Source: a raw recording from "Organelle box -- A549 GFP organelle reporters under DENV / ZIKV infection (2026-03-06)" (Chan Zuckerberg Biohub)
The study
Live A549 human lung adenocarcinoma cells, each well carrying one GFP-tagged organelle marker, are imaged in 3D every 6 h on a spinning-disk confocal, with Dengue virus, with Zika virus or uninfected (two wells). The collection allows organelles to be compared across these conditions. For this marker there are 9 Dengue, 9 Zika and 16 uninfected fields.

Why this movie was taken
It is one uninfected control field, from well B2; no virus was added. It was not chosen for what it shows and may be uneventful. Left: GFP-tagged TOMM70, a marker for the mitochondrial outer membrane, as a maximum projection that may not span the cells' whole depth. Right: label-free phase of the same field, one plane, reconstructed from brightfield. Both panels are grey. There are only 4 frames, at 0, 6, 12 and 18 h after the first; cells can move, divide or detach unseen between them. Scale 0.353 µm per pixel. GFP is shown at fixed contrast with gamma 0.7, and the brightest parts can saturate. There is no nuclear or infection channel, and no correction for bleaching, drift or focus. Fields of one well may overlap and are not independent replicates.

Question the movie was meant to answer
Without virus, what do the mitochondrial marker's distribution and the cells' number and shape look like over 18 h, as a baseline for the infected wells?

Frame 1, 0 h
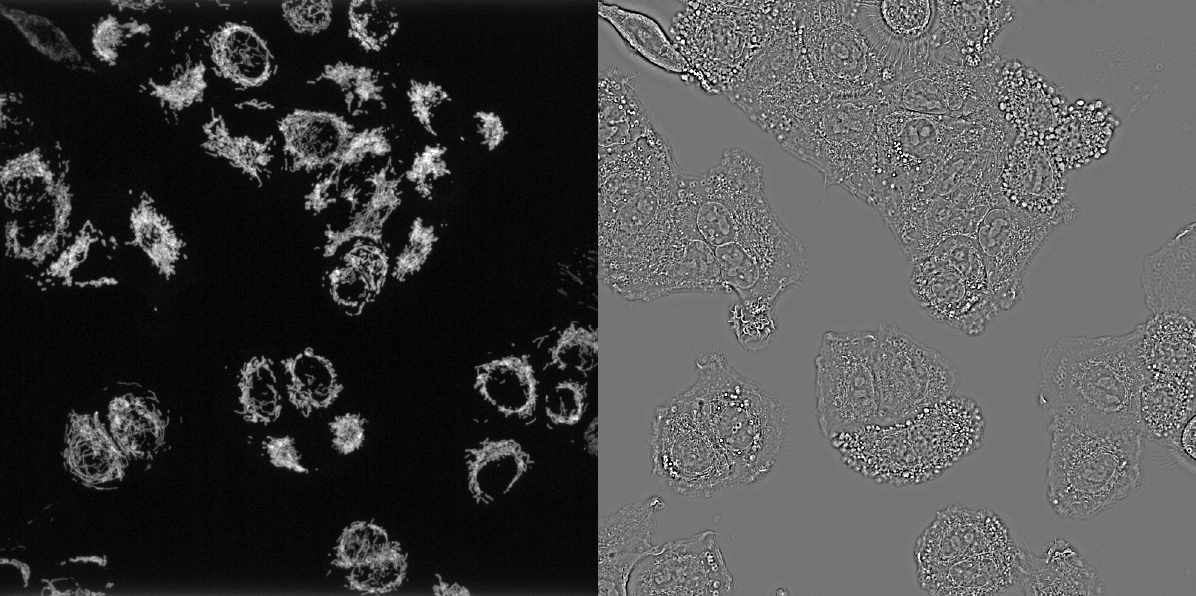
These A549 lung carcinoma cells carry GFP on TOMM70, an outer-membrane receptor that takes chaperone-delivered precursor proteins, including inner-membrane carriers, and passes them to the TOM import pore. The tag therefore outlines mitochondria whether or not they are respiring. Fusion, fission and transport along microtubules normally keep reshaping this network. In other work, TOMM70 also takes part in MAVS antiviral signalling [PMC7583919], and reports on dengue conflict: one viral protein is said to elongate mitochondria, another to block their fusion [PMC6288372]. This uninfected field asks how much network shape and cell number vary without virus.

At the start, most cells look attached and well spread, in cohesive islands covering roughly 60% of the substrate, so they have room to grow. Their mitochondria are mainly threads and short rods gathered around the nuclei, sometimes as open rings, while the thin outer cytoplasm holds few. The network already differs between neighbours: a lower-left pair has long separate filaments, a cell at the upper edge mostly short blobs, and others dense clumps, where stacking in the projection may hide individual threads. Several cells are packed with refractile granules, probably lipid droplets or vesicles, yet keep labelled mitochondria. Two round cells fringed by radial fibres, at the upper edge and cut by the right edge, may be in mitosis, though no chromosomes are resolved. A narrow, phase-bright cell near the upper left corner shows only dim, finely textured GFP, perhaps reflecting low expression or stress.

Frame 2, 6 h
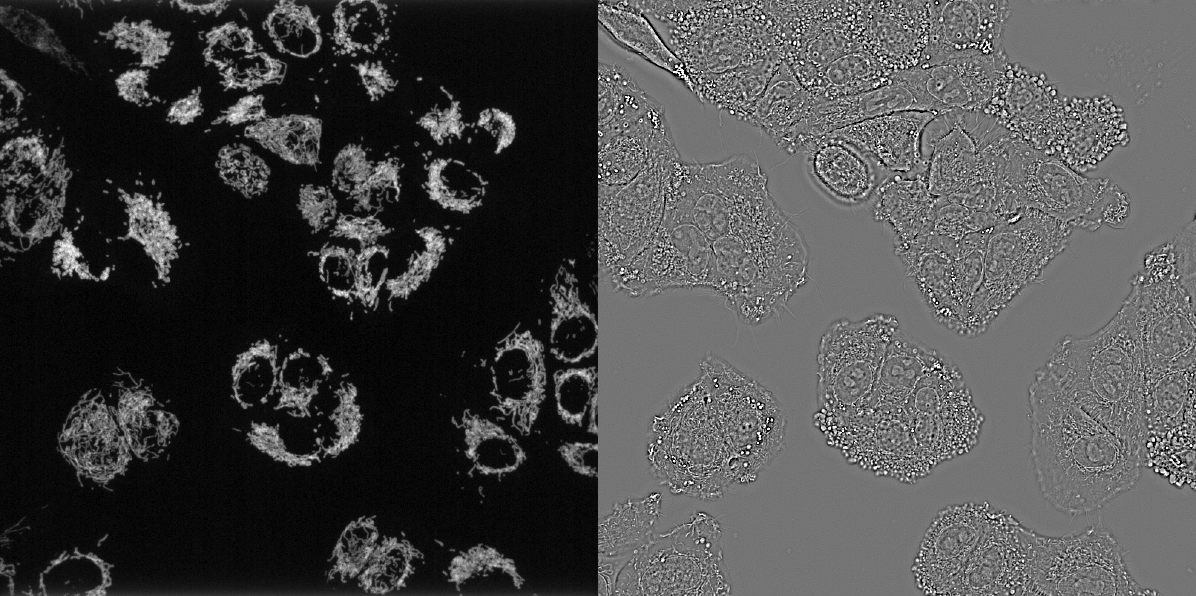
Without virus, this culture keeps remodelling, and one cell has probably entered mitosis. At the free edge of the upper island, a cell has rounded up with a phase-bright rim, and its mitochondria are now short pieces scattered throughout it, with no clear nuclear gap. In other cells, CDK1 activates the fission protein DRP1 at mitosis, which helps share mitochondria between daughters [PMC8595210]; no chromosomes are visible here to confirm it. The round cells of the upper and right edges are no longer seen, so they may have divided and respread, unseen between frames.

Nearby, a triangular cell's filaments run along its taut, phase-bright borders. Fine fibres cross a strip of newly bare substrate between this cell and its neighbours, as retraction fibres do, so the cells here have probably contracted and pulled apart as the island rearranged. In the central island, the heavily granulated part now shows its nuclei, two of them touching, and its two mitochondrial clumps have become a crescent along the outer margin. The lower-left pair keeps its threads, the upper-edge cell keeps its short pieces, and the narrow cell remains attached and dim.

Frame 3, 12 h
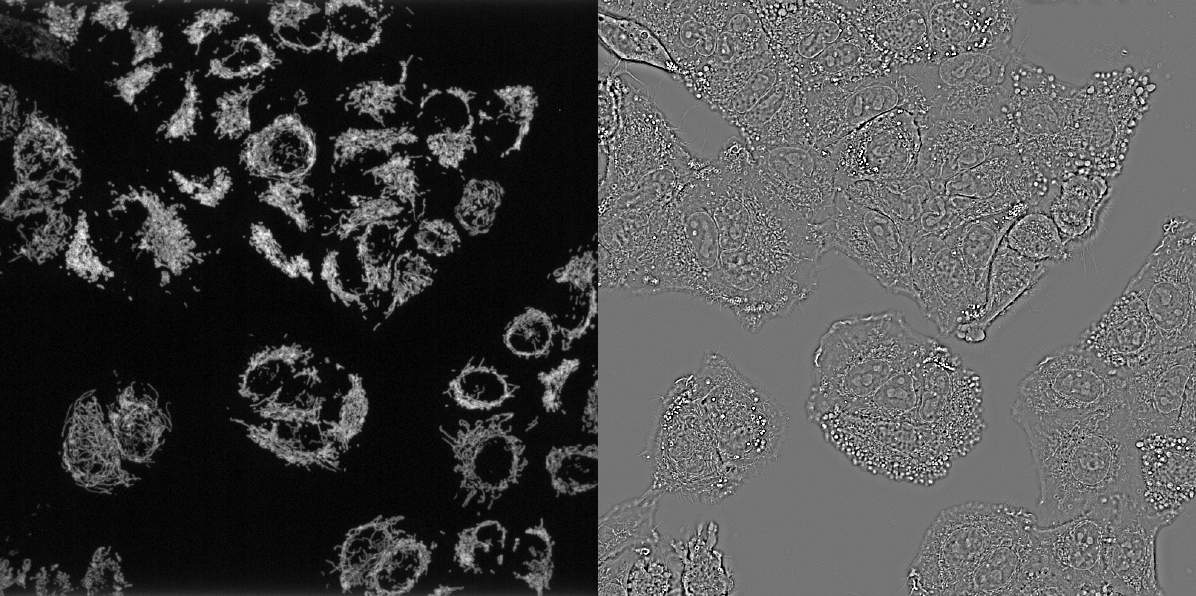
The uninfected culture is becoming more crowded, and its islands are merging: cells now cover nearly three quarters of the substrate, the left island meets the upper one, and the lower-right groups touch. The rounded cell from 6 h is gone from the closing gap, where flat cells now lie. This fits mitotic exit and respreading, though six hours without images cannot link it to particular daughters, or exclude detachment. More separate mitochondrial clusters now fill the upper island, consistent with proliferation, although cells may also have moved in.

Division probably continues elsewhere. In the lower-left corner, where one flat cell with a large nucleus lay, two contracted, blebbed cells now sit side by side with short, clumped mitochondria, as fresh daughters might. At the upper island's right edge, a rounded cell fringed by fibres has mitochondria throughout and no nuclear gap, so it too may be mitotic; the compact cells beside it may be recent daughters or local contractions.

The triangular cell has relaxed into a rounder shape, its filaments now encircling the nucleus. The lower-left pair keeps long threads, and one cell in the right-hand island has filaments radiating from a perinuclear ring. Elongated networks therefore occur here without virus, a caution when attributing elongation to dengue. The narrow cell persists, still dim.

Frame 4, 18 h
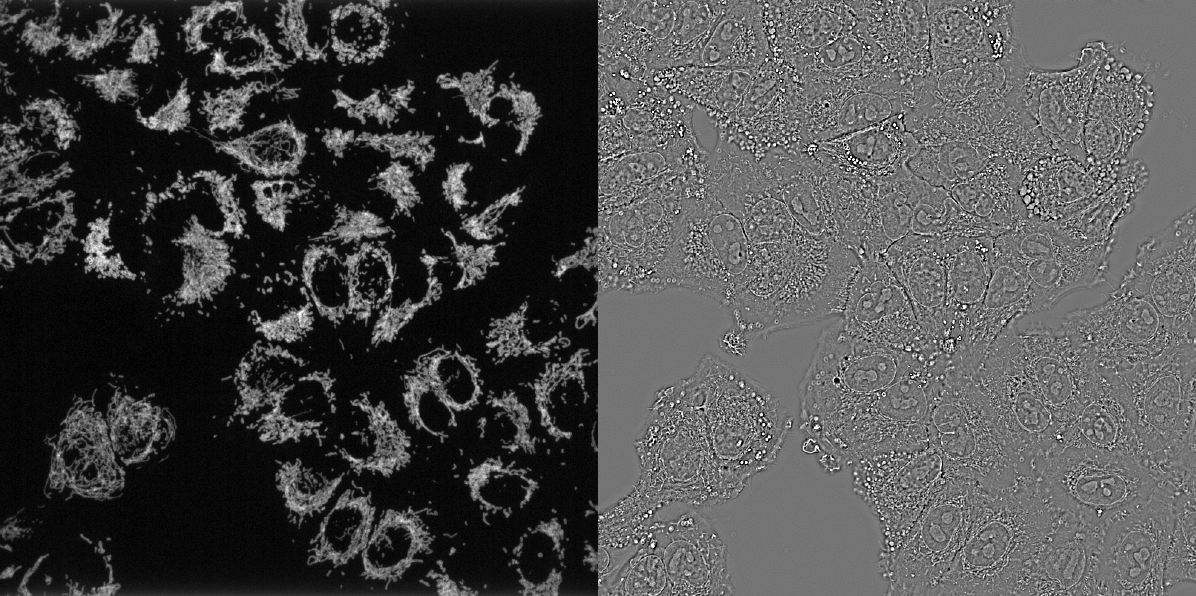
Without virus, the culture has become nearly continuous: cells cover about 84% of the substrate, and the central island has joined the upper and lower-right groups, leaving bare gaps mainly around the lower-left pair and beyond the upper island. Spreading and migration of edge cells must have contributed, and the larger number of mitochondrial clusters and nuclei fits continued division, though cells may also have entered the field. In the lower-left corner, the two contracted cells are gone and two neighbouring nuclei lie in flat cytoplasm, which supports a division there. At the upper island's right edge, most compact cells have given way to flatter ones with mitochondrial caps and clumps beside their nuclei, but one granule-packed, sharply bordered cell sits there.

Crowding has not collapsed the network. Mitochondria still form perinuclear rings and caps, with a few short pieces in the thin cytoplasm. The lower-left pair keeps long, curving threads, while one cell at the upper edge still holds mostly separate round and short mitochondria. The once triangular cell has tapered again, with filaments drawn into its tail. Near the lower-right group, two adjoining nuclear gaps share a figure-eight network, either two close daughters or one binucleate cell.

The narrow, dim cell is no longer recognisable among well-labelled neighbours; it may have detached, moved or respread. As a baseline, network shape varies more between cells than it shifts across the field over 18 h.

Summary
TOMM70 sits in the mitochondrial outer membrane and helps receive incoming proteins, so its GFP tag outlines mitochondria but does not report respiration. At 0 h the A549 cells formed separate islands, with threads and short rods gathered around their nuclei, and two cells were round. At 6 h a cell at the upper island's edge had rounded up, with short mitochondria scattered through it, probably in mitosis. Nearby cells had pulled apart, leaving fibres, and one triangular cell carried filaments along its taut borders. By 12 h the rounded cell was gone, the left and upper islands had met, and rounded or compact cells occupied the upper island's right edge. In the lower-left corner, two contracted cells replaced one flat cell and had flattened by 18 h, probably after division. By 18 h most islands had joined and most of the compact cells had given way to flatter ones. Spreading and migration closed the gaps, and division probably added cells. Rings, caps and threads persisted throughout, with networks remodelled between frames. A narrow, dimly labelled cell stayed until 12 h and was not recognisable at 18 h.

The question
The movie answers partly. Without virus, mitochondria stay largely perinuclear in all four frames, as rings, caps or threads, with short pieces at the periphery and no field-wide collapse or fragmentation. Single cells differ widely: one pair keeps long threads and one cell short, rounded pieces in every frame, so neither form alone marks infection. Cell cover rises from about 58% of the field to 64, 73 and 84%. By rough eye count, nuclei and mitochondrial clusters each rise from about 40 at 0 h to about 55 at 18 h, including cells cut by the edge. Clusters are not always single cells, and entry into the field cannot be separated from division. Most cells remain flat; rounding (0, 6 and 12 h) and compaction look local and mostly temporary. The label on mitochondria dims only about 10%. One field sampled every 6 h, without a nuclear marker, gives no division rate or network dynamics, and the other uninfected fields are needed to set the normal range.

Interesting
1. The lower-left pair keeps unusually long threads in all four frames and shows no sign of dividing, while a cell at the upper edge keeps short, round mitochondria over the same 18 h. The pair could have hyperfused mitochondria in stressed, slow-cycling cells, and the other cell a shift toward fission, or both could be stable variants. The persistence is clear; the cause is a guess. Minute-scale imaging with a cell-cycle reporter and DRP1 phosphorylation staining would test it.

2. Refractile granules look densest in small or contracted cells and sparser where cells have spread. The central island, still packed at 12 h, looks less so at 18 h, but one cell at the upper island's right edge is tightly packed at 18 h. Spreading may simply dilute the granules, or cells may consume lipid droplets; some may be surface blebs. My confidence is moderate, since phase shows one plane. A lipid dye with volumetric imaging, with and without a lipase inhibitor, would distinguish these.

3. Two adjoining nuclear gaps share a figure-eight network at 18 h. This suggests either a binucleate cell after failed cytokinesis or two close daughters; I cannot tell which. In the central island, touching nuclei beside one mitochondrial crescent recur at 6, 12 and 18 h, so such pairs or lobed nuclei can last. Membrane and DNA labels with frequent imaging would decide, and would show how often clusters miscount cells.

